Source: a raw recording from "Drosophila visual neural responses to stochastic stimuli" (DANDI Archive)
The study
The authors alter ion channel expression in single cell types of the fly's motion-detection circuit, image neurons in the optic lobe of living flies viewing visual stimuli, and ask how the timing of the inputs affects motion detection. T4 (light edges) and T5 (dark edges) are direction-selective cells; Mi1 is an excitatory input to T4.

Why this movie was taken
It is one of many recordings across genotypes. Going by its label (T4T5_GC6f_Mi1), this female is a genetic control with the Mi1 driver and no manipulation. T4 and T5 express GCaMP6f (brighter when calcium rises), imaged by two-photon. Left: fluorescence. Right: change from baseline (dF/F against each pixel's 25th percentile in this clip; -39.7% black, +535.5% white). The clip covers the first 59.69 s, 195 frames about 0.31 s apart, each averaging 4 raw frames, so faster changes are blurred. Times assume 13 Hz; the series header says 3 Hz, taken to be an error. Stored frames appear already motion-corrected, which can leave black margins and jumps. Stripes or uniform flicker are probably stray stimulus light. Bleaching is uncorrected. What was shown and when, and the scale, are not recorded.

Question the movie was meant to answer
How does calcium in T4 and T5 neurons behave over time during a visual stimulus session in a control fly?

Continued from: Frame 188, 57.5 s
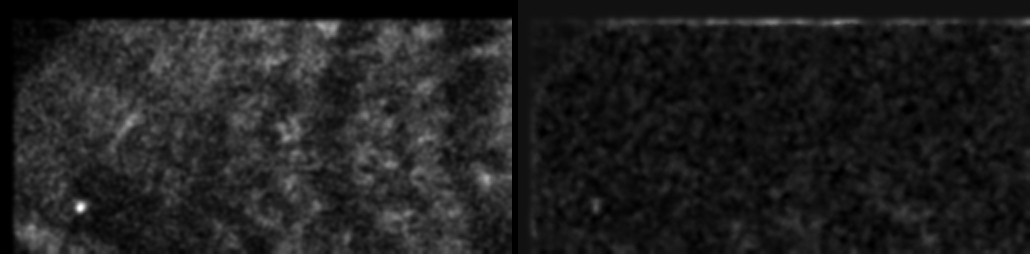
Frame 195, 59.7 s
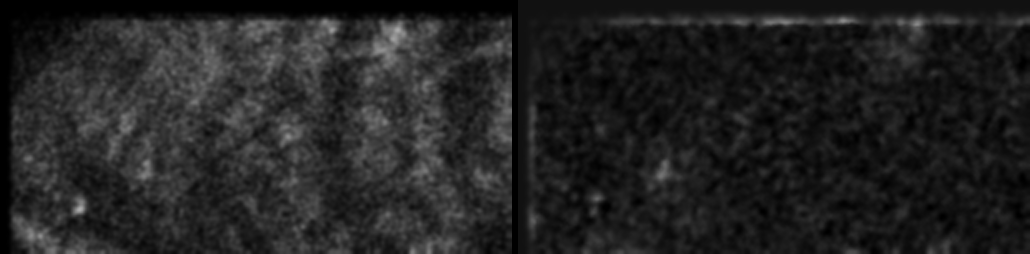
A local front of T4/T5 calcium crosses the second neuropil band from the lower toward the upper side, ending the quiet stretch. Weak dF/F first appears near the lower edge of the neuropil at 57.8 s. At 58.2 s a small spot and a short process farther in, on the side away from the slanting neurites, brighten in fluorescence and dF/F. By 58.5 s the spot has nearly gone, while the process has lengthened and gained a side branch and is at its brightest over 58.5-58.8 s. It is dimmer and broader at 59.1 s and near baseline by 59.4 s, as weak dF/F appears at the upper edge and strengthens by 59.7 s.

This rise and slower fall suit GCaMP6f, and the compact process barely shifts at 58.2-58.8 s, making calcium likelier than displacement. The order repeats that of 12.0-13.8 and 24.0-25.8 s, so a stimulus crossing retinotopic columns is more likely than spontaneous activity, and several other control flies also show activity between 56 and 60 s. The probable stray screen light starts to rise at the same time, as it did near 12 s.

A small site beside the slanting neurites appears at 59.7 s, when the compact process shows motion again. The clip ends before the front could be followed further.

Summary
T4 and T5 combine differently timed ON and OFF inputs to compute local motion direction, and GCaMP6f reports the calcium that follows. Here T4/T5 calcium stayed near rest for most of the minute and was broken by five ordered episodes. At 12.0-13.8 s a strong front moved from lower-edge spots through a forked neurite and the slanting neurites to upper-edge terminals. At 24.0-25.8 s a weaker run followed the same order along one neuropil band. At 32.3-34.8 s the strongest front ran the opposite way, from the upper-edge terminals and upper slanting neurites to a forked neurite and spots at the lower edge. A weak run at 44.9-46.8 s also went from upper to lower, and a local front at 57.8-59.7 s again from lower to upper. The frame jump at 32.6-34.2 s moved the tissue and image margin together, so it was an alignment effect, not a tilt of the brain.

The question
The movie largely answers this. In this control fly, T4/T5 calcium is low between brief episodes, each lasting about 2-3 s across the tissue and often under 1 s at one site, although weak elevations sometimes lingered for several seconds. At any instant no more than about a quarter of the central neuropil was strongly active, but the front at 32.3-34.8 s crossed more than a third of it. The spatial order, its reversal, and episodes at similar times in four other control flies make stimulus-driven activity the best explanation. The movie cannot identify the stimulus, separate T4 from T5, or give direction tuning or Mi1's role. Tonic calcium is hidden by the within-clip baseline, and 0.31 s sampling blurs onset and decay.

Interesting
1. The order of activity reversed between episodes, upward at 12 and 24 s, downward at 32 and 45 s. Edges moving in opposite directions over a retinotopic map would do this. I am fairly confident of the order, less so of the stimulus. Stimulus records and receptive-field mapping of each site would settle it.

2. A weak glow, present even outside the tissue, rose around 12 and 33 s and fell around 24-27 and 48-50 s. This is probably screen light, so the strong episodes may follow light edges and the weak ones dark edges, perhaps reflecting T4 and T5. Confidence is low to moderate. Imaging T4 and T5 with separate drivers would test it.

3. The upper-edge terminals and slanting neurites lit up during both strong fronts, although these ran in opposite orders. Different cells tuned to opposite directions may intermingle there, or single cells may respond weakly to their non-preferred direction. One pass each way cannot tell. Repeated edges in both directions, with cells labelled sparsely, would.

